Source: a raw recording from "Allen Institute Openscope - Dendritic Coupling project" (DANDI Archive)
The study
Awake head-fixed mice, free to run on a wheel, were habituated to Gabor-patch sequences and natural movies, whose patterns were violated in later sessions. The collection was made to ask whether coupling between apical dendrites and cell bodies depends on how well visual input matches predictions.

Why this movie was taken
It samples a session with reversed playback. Male mouse 690226 (Cux2-CreERT2;Camk2a-tTA;Ai93, 163 days), lateromedial visual area. Layer 2/3 pyramidal neurons express GCaMP6f (brighter when calcium rises). Two-photon planes recorded together: left, nominally 27 µm, aimed at apical dendrites (may include upper somata); right, 162 µm, aimed at cell bodies. Bright cells can ghost at the same spot in the other panel. Movies: 'worms' reversed 0.8-9.8 s; 'flower' reversed then forward 10.8-19.8; 'worms' forward then reversed 20.8-29.8; 'worms' reversed then forward 30.8-39.8; 'worms' reversed 40.8-49.8; blank screen between. Recorded running speed is about zero. 160 frames over 50.11 s, each averaging 3 raw frames (9.5 Hz), so brief events are blurred. Authors motion-corrected and denoised it; contrast is fixed separately per panel; scale not recorded, orientation uncertain.

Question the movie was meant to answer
Does calcium signal change in either plane during the clip, where and when, and is there any relation between planes or to the movies' timing and direction?

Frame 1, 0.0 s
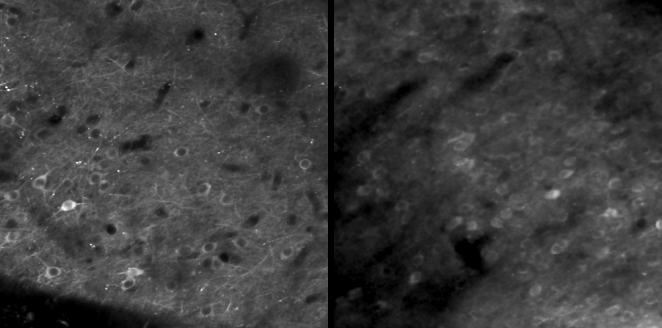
Layer 2/3 pyramidal neurons in the lateromedial area of visual cortex are at a blank screen, just before the first reversed movie. Their cell bodies and basal dendrites receive much of the feedforward visual drive, while their apical tufts, near the surface, gather feedback that may carry predictions. Spikes open voltage-gated calcium channels and can also propagate back into the dendrites, so GCaMP6f brightening reports somatic firing or dendritic calcium entry. The experiment asks whether the two compartments change together when familiar movies run backwards.

The superficial plane is a dense mesh of fine processes with bright puncta, but also upper somata, so it is not purely dendritic. Most somata in both planes are rings, because the sensor fills the cytoplasm and is largely excluded from the nucleus. Blood vessels and unlabelled cells probably make the dark gaps.

A few cells stand out: one filled soma with processes superficially, and a compact bright soma in the deeper plane. Either could be active, or could simply carry more sensor, with a filled nucleus; one frame cannot separate these. This is therefore a baseline, with no response yet shown, and no dendrite can be traced to a soma between the planes.

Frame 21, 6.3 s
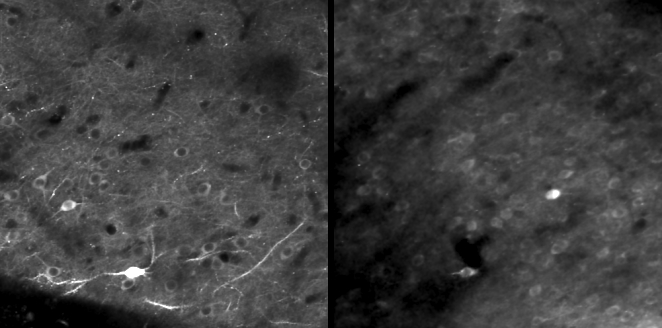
During the reversed movie, neurons and dendrites fire in separate episodes rather than the population responding together. The superficial soma near the dark tissue edge brightens by 2.2 s, eases by 5.4 s, then peaks at 6.3 s with its proximal dendrites lit, probably a burst of spikes back-propagating into them. A neighbouring ring-shaped soma flares around 3.2 s and has largely faded by 4.1 s.

The strongest early dendritic event is elsewhere: thick segments at the tissue edge flare together at 2.2-2.8 s and again, more weakly, at 4.7 s. Rising and falling together suggests one cell's branches, but its soma is not visible. A thinner, longer dendrite lights faintly at 2.2 and 6.3 s.

In the deep plane a soma by the dark gap peaks briefly at 2.8 s. The compact soma jumps by 4.1 s and stays bright, so it is active rather than merely sensor-rich. The leftmost filled superficial soma barely changes, favouring high sensor content. The new deep "cell" beside the gap matches the superficial soma's position and timing, so it is probably a ghost. One reversed clip cannot attribute any of this to direction.

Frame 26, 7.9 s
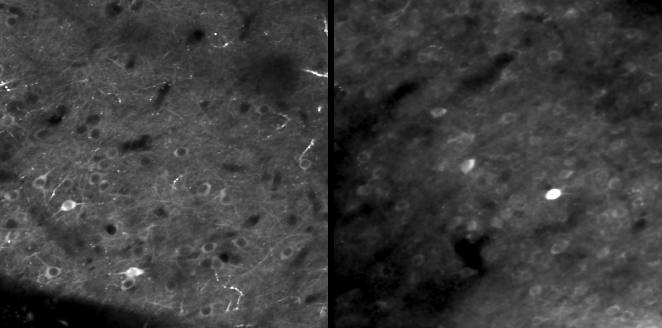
The active superficial neuron is recovering from its burst while activity passes to other cells, still within the reversed movie. Its dendritic signal falls to about a quarter of its peak rise by 6.6 s and is gone by 6.9 s. The soma looks bright until about 7.6 s only because it exceeds the display range: its unclipped ghost in the deep plane has halved by 6.6 s and is at about a quarter by 6.9 s. The soma is therefore decaying too, but more slowly. Thin dendrites have more membrane per volume and different buffering, so they probably clear calcium faster; in visual cortex layer 5, somatic calcium events are likewise slower than dendritic ones [PMC6974354]. Several nearby dendrite segments fade with it and may belong to this neuron.

In the deep plane, a central soma fires by 6.9 s and eases by 7.9 s, the compact soma climbs further from 7.2 s, and another brightens by 7.9 s. None has a comparably bright superficial match, so these are probably genuine. Superficial processes light from about 7.2-7.6 s, some beaded and possibly axonal. Their overlap with deep firing is not evidence of coupling without traced parent cells.

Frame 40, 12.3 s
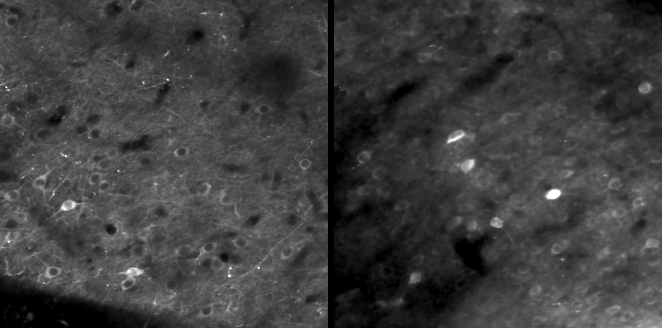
As the first movie ends, firing passes to a different set of deep somata around the blank. At 8.5 s the thick dendrite segments near the superficial tissue edge, which flared together at about 2.5 and 4.7 s, flare together again and have largely faded by 9.5 s, without a matching rise in any deep soma. Such a recurring flare may be a dendritic event or spikes from a parent cell outside the plane.

The compact deep soma decays slowly to about 10 s. The central soma refires strongly, already bright in the 9.8 s frame that spans the movie's end and saturated by 10.1 s; an offset response would need almost no delay, so this firing more likely began independently. Its crescent-shaped neighbour joins by 10.7 s. Both precede the flower movie, so they are not responses to its content. After flower onset, the compact soma is bright again by 11.3-11.7 s with its process lit, and a soma above the dark gap brightens by 11.7 s; others join by 12.3 s as the central cell fades.

The superficial plane shows only scattered, brief segments meanwhile, so no consistent relation between planes emerges. One onset cannot establish visual drive.

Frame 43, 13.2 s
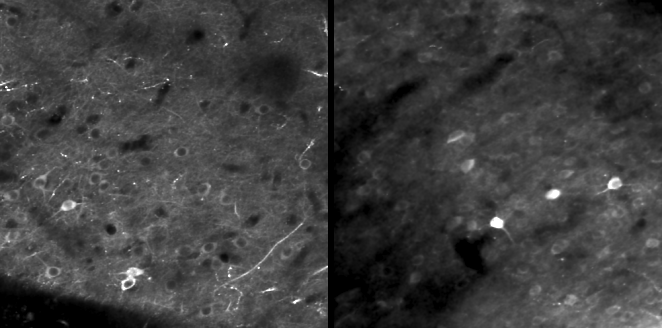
About two seconds into the reversed flower movie, firing spreads through the deep plane in sequence, now alongside strong dendritic activity. The soma above the dark gap climbs through 12.6 s to a peak at 12.9 s with its proximal dendrite lit, as expected if successive spikes accumulate calcium. A soma to its right starts at 12.9 s and is bright with two processes by 13.2 s. One near the far edge peaks at 12.6 s and fades, while the central pair and compact soma decline.

Superficially, one long dendrite lights along its whole visible length, rising at 12.6 s, peaking at 12.9 s and dimming by 13.2 s, and a separate group of short segments flares as it fades. Its rise matches the gap-side soma, making back-propagation from that cell possible, but with several cells active and no traced link, coincidence is equally plausible. A ring-shaped superficial soma touching the edge neuron fires at 12.9-13.2 s; it is not the ring-shaped cell that flared at 3.2 s. The staggered timing suggests cell-specific drive, perhaps by movie content.

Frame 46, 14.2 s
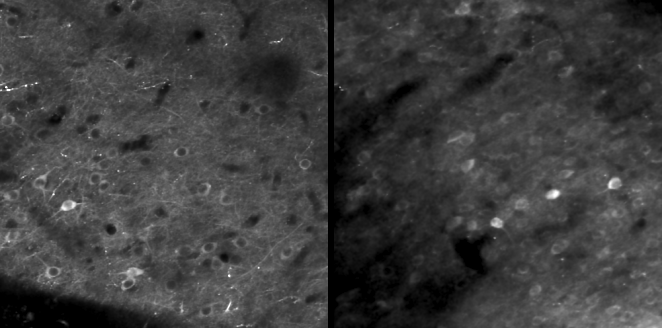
The firing sequence now subsides although the reversed flower movie is still running, so these cells are not simply held active while a movie is on; their preferred content may have passed, or they may have adapted. In the deep plane, the gap-side soma and its process dim steadily from 13.2 s. The soma to its right stays near peak until 13.6 s, then loses its process signal by 14.2 s while its body remains bright, again fitting faster calcium clearance in thin dendrites. The compact soma fades only slightly. A dimmer ring-shaped soma between it and the gap-side cell appears by 13.6 s and persists, and another brightens at the far upper edge by 13.9 s, so activity is still being handed on.

Superficially, the long dendrite is almost dark by 13.6 s, ahead of both deep candidates; this neither confirms nor excludes either as parent. The paired somata also fade. Thick segments near the tissue edge flare at 13.6-13.9 s and largely fade by 14.2 s as the brightest deep cells decline, so the planes do not simply rise and fall together.

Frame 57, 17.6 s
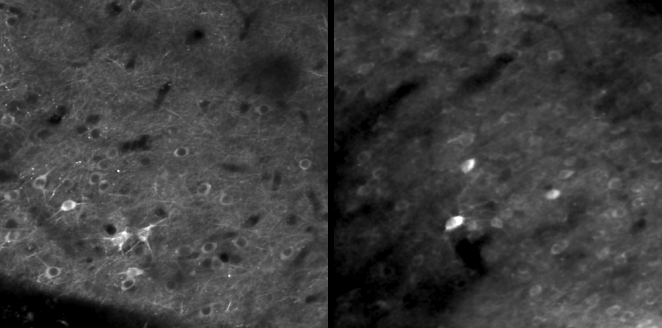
The clearest candidate for coupling so far appears as two deep somata fire strongly after a lull. The central deep soma and one beside the dark gap brighten between 16.4 and 17.0 s; the gap-side cell is brighter still by 17.6 s, when two branched dendritic clusters light almost directly above it. The clusters were dark at 17.0 s and are branched and slightly offset, so a simple ghost is unlikely. They may be this cell's apical tuft, recruited as its burst strengthened, since back-propagation itself takes only milliseconds; another superficial cell's dendrites remain possible without a traced trunk.

Earlier, the compact soma refires by 14.8 s with two upper deep somata, then all decay. A long superficial dendrite and thick segments near the tissue edge peak at 15.8 s and vanish by 16.4 s without a deep partner. If reversal occurs midway, near 15.3 s, no population-wide response marks it, and the later firing may simply follow content.

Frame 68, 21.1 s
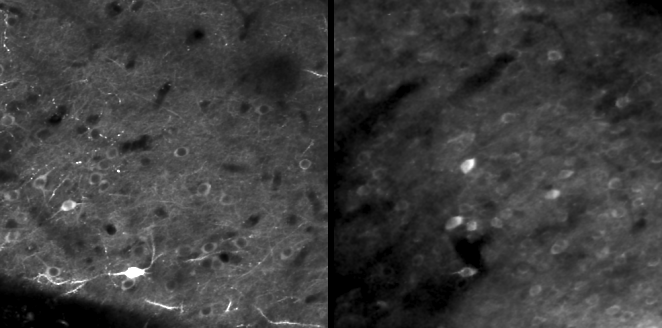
A superficial neuron fires strongly around the start of the forward "worms" movie, after a quiet spell. This is the soma near the dark tissue edge that burst during the first clip. It is only slightly above rest at 20.5 s, clearly bright with some dendrites lit in the 20.8 s frame that spans onset, and saturated by 21.1 s with dendrites lit on both sides, consistent with back-propagating spikes. A rise this early leaves little time for a visual response, so the burst may have begun just before the movie. Its deep match beside the gap is again probably a ghost. The central deep soma and a small one above the gap brighten mainly at 21.1 s, so these are better candidates for an onset response.

Earlier, the branched clusters are dark by 18.3 s while the gap-side soma stays bright and decays slowly. This fits fast dendritic clearance but does not establish a link. The thick segments near the tissue edge flare together at 18.3 and 19.2 s and again during the blank at 20.5 s, joined by other superficial processes while the deep plane stays quiet. Visual motion is therefore not required, and their parent soma may lie outside the deep plane.

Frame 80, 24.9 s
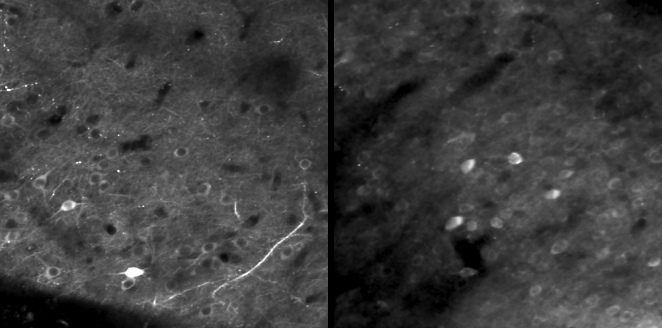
Neurons fire in sequence through the forward movie. The central and upper gap-side deep somata, which also fired together near 17 s, peak by 21.7-22.4 s with fine processes lit, then decay, so they may share input. No branched clusters reappear above the gap-side cell, weakening the earlier suggestion that they are its tuft.

The superficial edge neuron loses its dendritic signal by 21.7-22.4 s, then fires a second burst by 23.6 s. The same proximal dendrites and the same distant segments light as at 6.3 and 21.1 s, so these segments are probably its own branches. They are distinct from the thick edge group that flared at 20.5 s, which stays dark during this second burst. Its deep ghost flares and fades too.

A far-edge deep soma fires by 23.0 s and fades before a long, forked superficial dendrite peaks at 24.9 s. This is the dendrite that lit at 12.9 s; the deep soma it matched then barely changes now, which argues against that cell as its parent. The soma right of the central cell brightens at 23.6 and again at 24.9 s, only partly matching it. Firing during a continuous forward stretch shows that reversal is not required.

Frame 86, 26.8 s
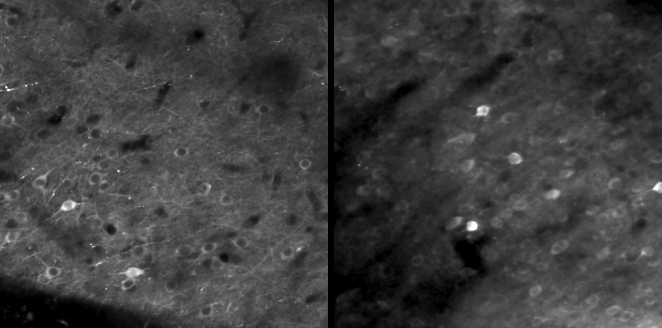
The deep neurons hand activity to a new subset around the clip's midpoint, near 25.3 s, where playback probably reverses. The soma right of the central cell strengthens from 25.5 to 26.2 s and dims by 26.8 s. A faint soma below it, joined to a process visible by 25.2 s, peaks at 25.5 s and fades. The small soma above the gap climbs from 25.5 s to saturation by 26.2 s, probably through a burst of spikes. An upper soma and a far-edge one follow by 26.8 s.

The starts are staggered over more than a second, and similar handovers occurred during unchanged playback, so new movie content explains them as well as a reversal signal does.

The long superficial dendrite stays bright until 25.2 s, then collapses by 25.5 s, while the superficial edge soma declines slowly. The superficial plane stays mostly quiet through the deep burst, with only short segments lighting at 26.8 s, so strong somatic firing here has no clear superficial partner.

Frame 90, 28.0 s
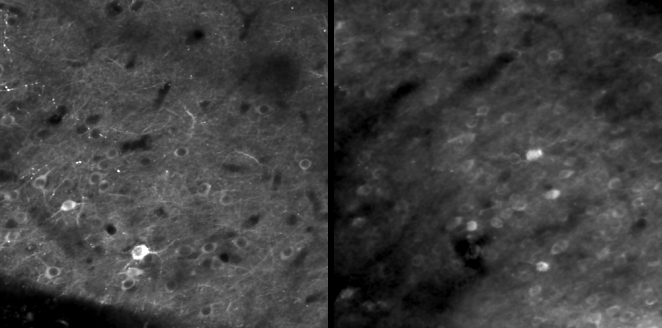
Deep neurons pass activity on again during what is probably the reversed half, roughly two seconds past the midpoint. The upper and central-right somata, and the small one above the gap, dim at different rates, while others peak briefly: a pale soma with a process at 27.1-27.4 s, then a ring-shaped one at 27.7 s. A soma beside the fading central-right cell jumps from near-baseline at 27.7 s to saturation by 28.0 s with fine processes lit, probably a spike burst; a lower soma rises with it.

Two superficial dendrite segments flank the position above that jumping soma, but one is faintly lit by 27.4 s and both by 27.7 s. Back-propagation from that burst therefore cannot explain their onset; local dendritic input or another parent cell could.

Separately, a superficial ring-shaped soma next to the edge neuron climbs from 27.4 s and lights its proximal dendrites. The ring appearing inside the deep gap is probably its ghost.

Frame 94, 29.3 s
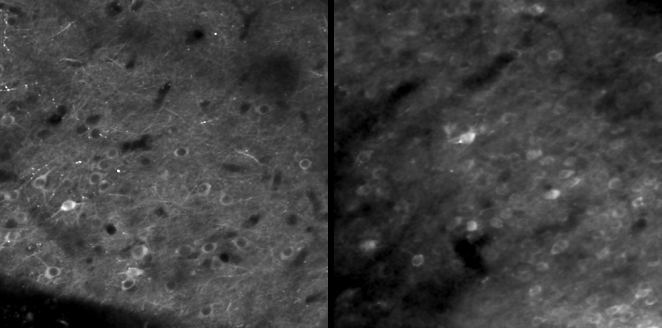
The previous bursts end quickly and the deep plane recruits yet another set before the movie stops. The deep soma that saturated at 28.0 s and the lower one both fall steeply by 28.7 s, as expected for short spike bursts. Of the two superficial segments flanking the first, one is nearly gone by 28.4 s and the other persists through 29.3 s, so neither tracks its calcium. The superficial ring-shaped neuron loses its dendritic signal first, then its somatic signal by 28.7 s; the ring in the deep gap vanishes with it, supporting a ghost.

A left-edge deep soma brightens by 28.7 s, and by 29.3 s a soma next to the crescent-shaped cell jumps with a process lit, while a separate ring-shaped cell begins to rise. The jumping cell is not the central soma that fired near 10 s: that one stays at baseline and the crescent cell changes little. A different neighbour is therefore recruited, before the 29.8 s offset, so an offset response is not needed.

Short superficial segments light far from these cells, giving no clear evidence of coupling.

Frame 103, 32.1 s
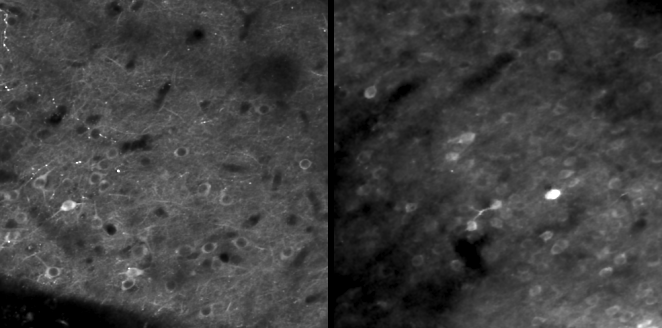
Firing subsides into the blank, and a superficial dendritic event then begins just before the next reversed "worms" movie. The deep soma beside the crescent-shaped cell dims after 29.6 s, while a ring-shaped soma left of the gap peaks around then and decays. A long superficial dendrite, dark at 30.3 s, is already faintly lit along its length at 30.6 s, before the 30.8 s onset; it strengthens through 30.9 s, peaks at 31.2 s and is gone by 32.1 s. This suggests a regenerative or back-propagating event that the movie did not start, although onset could have boosted it.

Several other segments light with it, including a forked one roughly above the compact deep soma, which is also bright at 30.9 s. That overlap is compatible with coupling, but the soma is brighter still at 32.1 s with the fork dark, so any link is not fixed.

By 32.1 s, the small soma above the gap and a neighbour brighten with a process spanning them, already rising at 31.5 s; its parent is unclear. The superficial plane is then largely quiet.

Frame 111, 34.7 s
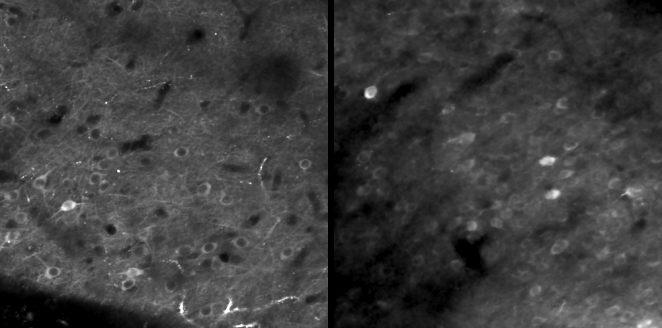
The superficial plane produces one of its strongest dendritic events yet, late in the reversed half and before the probable midpoint reversal at 35.3 s. The thick, branched dendrites near the tissue edge show small lit segments at 34.4 s and are saturated by 34.7 s, joined by a curved segment farther from the edge. This is the group that flared together before, including in a blank, so a response to reversal is not the cause; a local regenerative event or an unseen parent cell remains plausible.

One deep cell does fire near that time. A soma above the compact one jumps by 32.8-33.1 s, dips by 34.0 s and fires again at 34.4 s, as the dendrites begin to light. Its first, larger burst lit none of them, so it is a weak candidate for their parent. Otherwise deep firing had already passed on: the left-edge soma brightens by 32.5 s, a lower far-edge soma is brightest at 33.1 s and an upper crescent-shaped one around 33.7-34.0 s, and both fade. The process above the gap dims before its lower soma. The superficial edge neuron brightens only modestly at 33.1 s.

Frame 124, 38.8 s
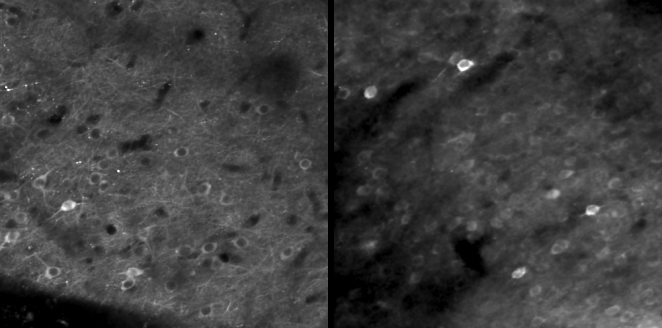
Around and after the probable midpoint reversal, near 35.3 s, firing again passes between cells. The thick superficial dendrites stay bright through 35.3 s and largely collapse by 35.9 s, with one branch still lit at 36.2 s, so that strong event preceded the switch. Meanwhile the deep soma above the compact one fades; its second burst coincided with those dendrites but its first, larger one did not, so it is an unlikely driver. A lower deep soma appears by 35.6 s and a left-side one by 35.9 s, after the reversal, but a far-corner soma peaking with them was already lit beforehand. This could be a response to the switch or another ordinary handover.

By 36.6 s a superficial left-edge neuron fires as several long dendrites light, probably including its own back-propagated signal. Most fade by 37.5 s, while the deep plane is declining.

New deep somata then take over: a lower one by 37.5 s, one to its upper right by 38.1 s, and an upper ring-shaped cell climbing from baseline at 37.8 s to saturation at 38.8 s with a process lit. No superficial dendrite visibly tracks this final burst.

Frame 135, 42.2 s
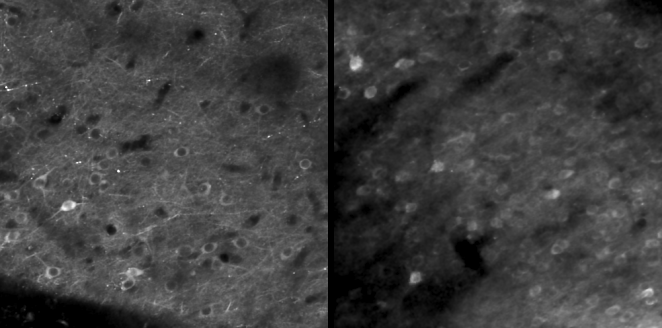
The deep neurons that were firing wind down before the movie ends, and a new set is recruited from the blank onward. The upper ring-shaped soma and one beyond the gap peak at 38.8-39.1 s, are already dimming at 39.4 s and are near baseline by 40.0-40.3 s. Their decline begins before the 39.8 s offset, so loss of the movie did not start it.

During the blank, superficial dendrite segments peak at 40.3 s and are gone by 41.0 s while the deep plane stays quiet at their peak: another dendritic event without a visible somatic partner.

A deep far-corner soma, dark at 40.3 s, is already very bright at 40.7 s, just before the next reversed "worms" clip starts at 40.8 s, and peaks at 41.0 s before decaying. Its burst is therefore probably spontaneous rather than onset-evoked. By 42.2 s several others brighten, including an upper-left soma that was dark at 41.6 s; its neighbour was already rising. Short superficial segments and beaded, possibly axonal, processes light as well, without clearly tracking any of these cells.

The superficial edge neuron, active by 2.2 s in the first reversed clip, shows no comparable burst here, so its response is not reliably tied to reversed onset.

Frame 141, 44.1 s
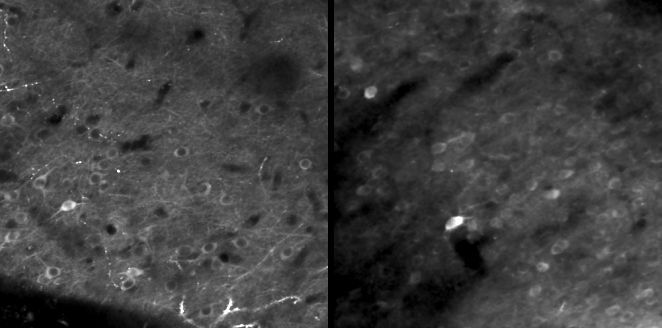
Two separate groups of superficial dendrites fire in alternation near the tissue edge, and a deep soma then fires strongly beside the gap, all within unchanged reversed playback. The thick segments, which have lit together throughout, brighten at 42.5-42.9 s and dim as thinner ones farther along the edge light at 43.2 s. The thick group re-ignites by 43.8 s, with its long branch lit at 44.1 s. The thinner group also lit just before the thick one at 13.2-13.6 s. The two are probably different cells' branches, perhaps receiving related input, while segments within each group act as a unit; local dendritic spikes or unseen somata could drive either.

In the deep plane, the upper-left soma decays as its neighbour peaks at 42.9-43.2 s, and a ring-shaped soma flares briefly at 43.5 s. The soma on the gap's upper border starts rising by 43.5 s and is saturated at 43.8 s with fine processes lit, probably a spike burst. It coincides with the thick dendrites' second, stronger flare, but cannot explain their first, and they lie well to one side. Shared input or coincidence is therefore as plausible as coupling, and no direction switch is needed.

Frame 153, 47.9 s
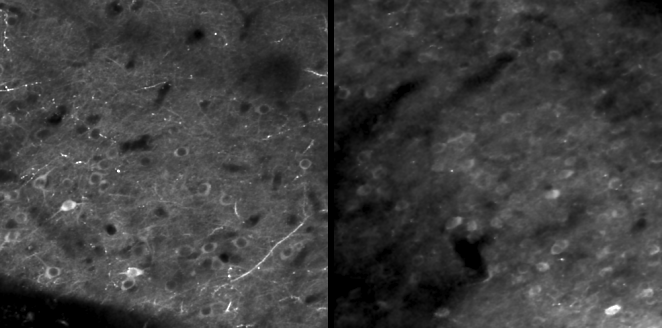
The strong superficial event and the neighbouring deep burst now separate, arguing against stable coupling between them. The thick edge dendrites stay bright through 44.8 s and fade by 45.4-45.7 s, while the gap-side soma dims, then fires again to saturation by 46.0 s without relighting them. A left-edge ring-shaped soma and an upper one join that second burst, and all three decline by 47.3 s.

Two other pairings overlap more closely. A superficial dendrite almost directly above a far-edge deep soma lights by 44.4 s, while that soma is still at baseline; the soma rises at 44.8 s and peaks at 45.1 s as the dendrite fades. Dendrite-first order does not fit back-propagation from that cell; dendritic drive of the soma, or another parent, would fit better. Then, by 47.9 s, a far-corner soma jumps to saturation as a long superficial dendrite lights nearby; both were near baseline at 47.3 s. However, this is the dendrite that lit at 12.9 and 24.9 s, when the far-corner soma was silent, so it is probably not that cell's. Other superficial segments light at 47.9 s too. Reversed playback is unchanged throughout, so no switch is needed.

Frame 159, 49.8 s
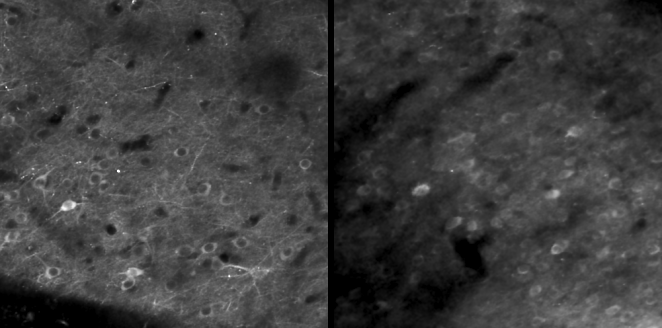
Deep neurons keep handing activity on up to the end of the reversed clip, and the far-corner pairing weakens further. The far-corner soma fades from 47.9 s and is near baseline by 48.8 s, whereas the long superficial dendrite peaks with side branches at 48.2 s. At 48.5 s it is still bright, now continuous with a lit segment reaching the tissue edge, the same extension seen as it faded near 25 s. Elsewhere dendrites lost signal before their somata, so this reversed order, together with its two earlier episodes without that soma, favours another parent cell.

A deep soma to the right of the gap jumps at 48.5 s, peaks at 48.8 s and decays. A branched superficial dendrite roughly above it appears only at 49.5-49.8 s, too late to reflect that burst. A left-side soma and an upper one brighten meanwhile. These rises began before the 49.8 s offset, so blank onset did not start them. Across the clip, both planes are active and superficial branches recur in fixed groups, but neither stable coupling between planes nor a direction-specific response is shown.

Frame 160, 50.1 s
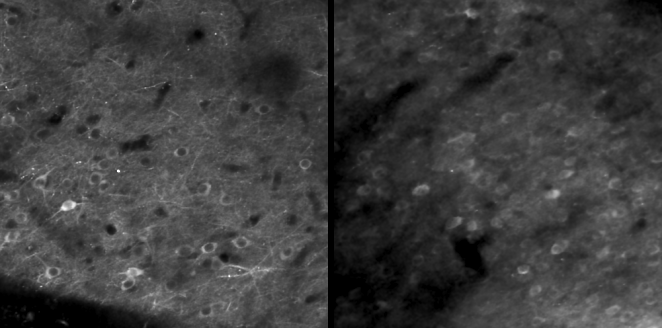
Deep neurons make one last handover as the screen goes blank. A small soma right of the dark gap strengthens into a clear cup, and one at the far upper edge goes from barely visible to bright. Meanwhile the left-side soma and one on the upper right dim, the latter sharply, as their calcium probably clears. GCaMP6f is fast enough for an offset response within 0.3 s, but the right-of-gap cell was already lit at 49.8 s, and similar handovers occurred during unchanged playback.

The branched superficial dendrite dims only slightly and a thinner one fades. Neither tracks the rising right-of-gap soma, which lies to one side of the branched dendrite.

The recording therefore ends as it ran: calcium changes repeatedly in both planes, as staggered, cell-specific bursts and brief dendritic events. Some overlap, but none recurs as a stable pair. With few repeats and no traced trunks, this clip neither demonstrates nor rules out coupling or direction preference.

